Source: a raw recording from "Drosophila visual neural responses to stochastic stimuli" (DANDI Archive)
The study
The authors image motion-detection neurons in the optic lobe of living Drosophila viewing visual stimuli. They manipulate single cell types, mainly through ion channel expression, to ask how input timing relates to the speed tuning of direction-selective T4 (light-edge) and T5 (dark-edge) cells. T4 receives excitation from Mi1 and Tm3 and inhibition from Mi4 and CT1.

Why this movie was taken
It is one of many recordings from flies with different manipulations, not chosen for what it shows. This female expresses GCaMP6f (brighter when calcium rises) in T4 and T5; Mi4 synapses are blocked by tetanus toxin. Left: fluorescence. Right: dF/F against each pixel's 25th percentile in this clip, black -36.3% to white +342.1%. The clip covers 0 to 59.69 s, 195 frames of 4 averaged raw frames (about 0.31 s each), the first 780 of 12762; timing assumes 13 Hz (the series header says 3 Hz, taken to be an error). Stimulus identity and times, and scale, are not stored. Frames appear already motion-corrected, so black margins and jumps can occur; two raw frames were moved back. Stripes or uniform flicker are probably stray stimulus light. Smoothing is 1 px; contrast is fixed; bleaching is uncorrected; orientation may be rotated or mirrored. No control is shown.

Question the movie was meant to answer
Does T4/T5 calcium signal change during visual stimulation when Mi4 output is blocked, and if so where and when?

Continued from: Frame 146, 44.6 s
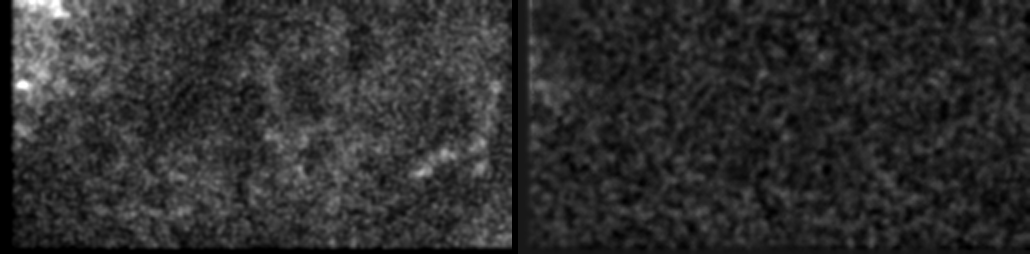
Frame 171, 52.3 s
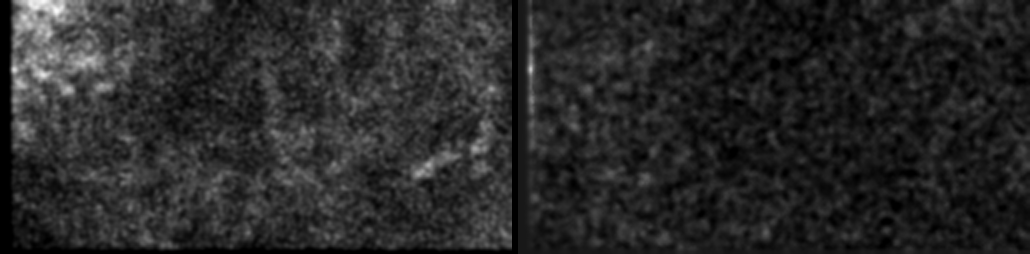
The T4 and T5 neurites have one brief, broad rise at 49.2 to 49.5 s in an otherwise quiet stretch. Typical dF/F doubles from about 10% to 22%, and a patch between the mid-neuropil band and the bundle beside the signal-poor pocket goes from about 6% to 41%. It is down to 27% at 49.8 s and 11% at 50.2 s. A weaker field-wide bump came at 46.8 to 47.1 s. The dimmest tissue joins both, so stray stimulus light contributes, but the patch rises well above it and decays gradually, as calcium in fine processes would. Some other flies of the series are also active between about 46 and 52 s, though at different moments.

An oblique process sharpens in the patch at 49.5 to 49.8 s while the bundle holds its place, so a small focus change is possible.

After 50.2 s the common level falls to a few per cent, as if the stimulus light had dimmed. The bright corner changes mainly as different processes come into view. Its outer neurite is lost by 45.8 s, it sharpens partly at 48.6 s, and it resolves into a row of puncta by 52.3 s with weak, scattered dF/F. The intense margin line is again tissue entering a mostly blank strip. Mi4 block still leaves no long-lasting response.

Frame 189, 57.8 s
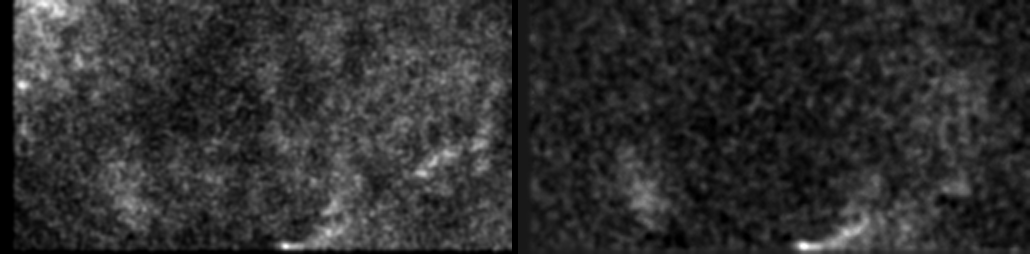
The T4 and T5 neurites stay near calcium baseline until about 57 s, apart from a small local event, then begin a rise at several separate sites by 57.5 s. Typical dF/F is mostly below 8% until 57.2 s and reaches 14% at 57.8 s. An oblique process at the lower margin lights up first, with its brightest end at 57.5 s. A diffuse patch below the bright corner follows, from about 9% to 50% at 57.8 s, and haze spreads around the bundle beside the signal-poor pocket. Common visual drive to many fine processes could produce this, and several other flies of the series brighten from about 57 s.

Unlike at 33.5 s, the bundle keeps its shape and its upright neighbour remains, so a large focus change is less likely. Movement is not excluded: a similar oblique process appeared during that earlier jump, its brightest end touches the poorly sampled edge, and bright-corner puncta soften.

The earlier event ran from 54.2 to 55.1 s. The bright corner rose to about 35%, a punctum appeared at its outer margin, and a thin streak formed below it, gone by 55.4 s. Sharp lines and the margin punctum suggest neurites passing through focus, though calcium in one process is possible. T5 could respond independently of Mi4 block.

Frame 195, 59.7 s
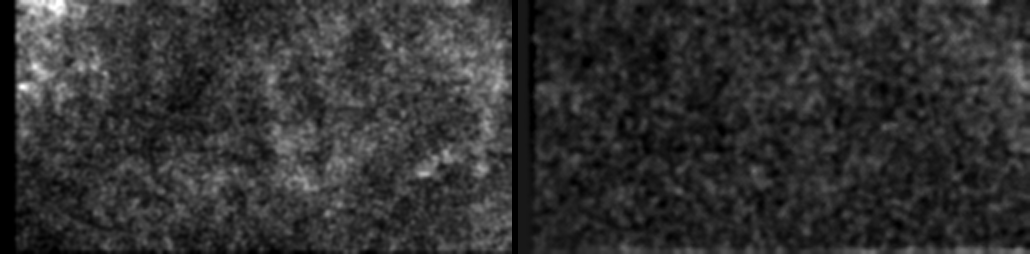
The local T4/T5 responses of 57.8 s fade over about 1.3 s, but the population does not return fully to baseline. The patch below the bright corner is the better-supported calcium signal. It holds near 50% dF/F at 58.2 s, breaks into puncta at 41% by 58.5 s, and falls to 27% and then 12% at 59.1 s. That graded fall suits GCaMP6f decay after a brief calcium entry, and the bundle beside the signal-poor pocket keeps its place meanwhile. Its changing texture leaves some room for refocusing. The lower-margin process shrinks and changes shape by 58.2 s, so calcium decay and loss of focus are both possible. The bundle region stays near 38% to 58.5 s as its outline shifts, so it is ambiguous.

Typical dF/F stays at about 13 to 14% and climbs to 19% at 59.7 s. The group on the side away from the bright corner, active at earlier episodes, rises again from 17% to 45%, with faint signal at the far margin. Movement may add to this, but other flies of the series are also brightening now, so a new visually driven rise is likely beginning.

The clip thus ends as T4/T5 tissue becomes active again. Without stimulus times, a T4/T5 distinction or an untreated control, it cannot show what Mi4 block does.

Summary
T4 and T5 neurons compute the direction of light and dark edges by combining inputs offset in space and time, then send axons to direction-specific lobula plate layers. T4 here should lack Mi4's inhibition but keep that from CT1 and C3; T5 does not depend directly on Mi4. GCaMP6f reports their calcium but also shows resting neurites, which shift as the brain moves.

The cells alternated between quiet and active episodes. A diffuse rise at 0.3-0.9 s faded by about 2.5 s. A curved mid-neuropil band rose at 9.8-10.5 s, a local group at 10.8-12.0 s and the bright corner at 12.0-13.5 s, while the whole field stayed raised until about 15 s. Shorter rises came at 23.4-24.6 s and 49.2-49.8 s. Activity at 33.2-36.3 s included a patch near the upper edge that reached about 90% dF/F, and overlapped abrupt movement. Several sites rose at 57.5-58.8 s, and the field was rising again at 59.7 s. It was quietest at about 3.7-7.4, 28-32.3 and 50.5-57 s. A weaker common level at 8-22 and 33-49 s, shared by the dimmest tissue, was probably stray stimulus light.

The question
T4/T5 calcium probably does change during visual stimulation with Mi4 blocked. The clearest rises are the group at 10.8-12.0 s, the bright corner at 12.0-13.5 s, the upper edge at 34.8-36.0 s and the patch below the corner at 57.8-58.5 s. Stimulus times are not stored, but five other flies of the series, two with the same Mi4 block, two with reduced Mi4 calcium channels and one with altered Mi1, rise and fall in overall brightness at closely matching times, and most match in local activity too. This points to a shared visual stimulus, although stray light explains part of the field-wide match. Most rises are local and last about one to two seconds; none is sustained. T4 and T5 cannot be separated, and none of the compared flies is an untreated control, so the size and speed of the responses cannot be attributed to Mi4 block. A steadily raised calcium level would be hidden by each pixel's own baseline.

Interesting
1. At 9.8-13.5 s activity passed from the band to the group and then to the corner. It could be a stimulus crossing neighbouring columns of the eye's map, or drive to different cell types at different moments. Confidence is moderate that the cells were visually driven, low for a travelling pattern. Stimulus-aligned repeats and a calcium-insensitive red reference would test it.

2. The bundle beside the signal-poor pocket repeatedly stays bright with little dF/F. It could be thick or densely packed neurites, strong GCaMP6f expression, or tonically raised calcium. I am fairly confident that its signal is persistent, but not of the cause. A structural marker and calibrated or lifetime calcium imaging could distinguish these, with anatomical tracing to identify the neurites.

3. The rise at 33.2-36.3 s began with an abrupt movement. The stimulus may have driven the cells and startled the fly together, and a behavioural-state effect is possible, since walking or flying enhances responses of fly motion-sensitive neurons in other work [PMC4443275]. Confidence is low. Fast volumetric imaging with a reference fluorophore and simultaneous behaviour video could test it.

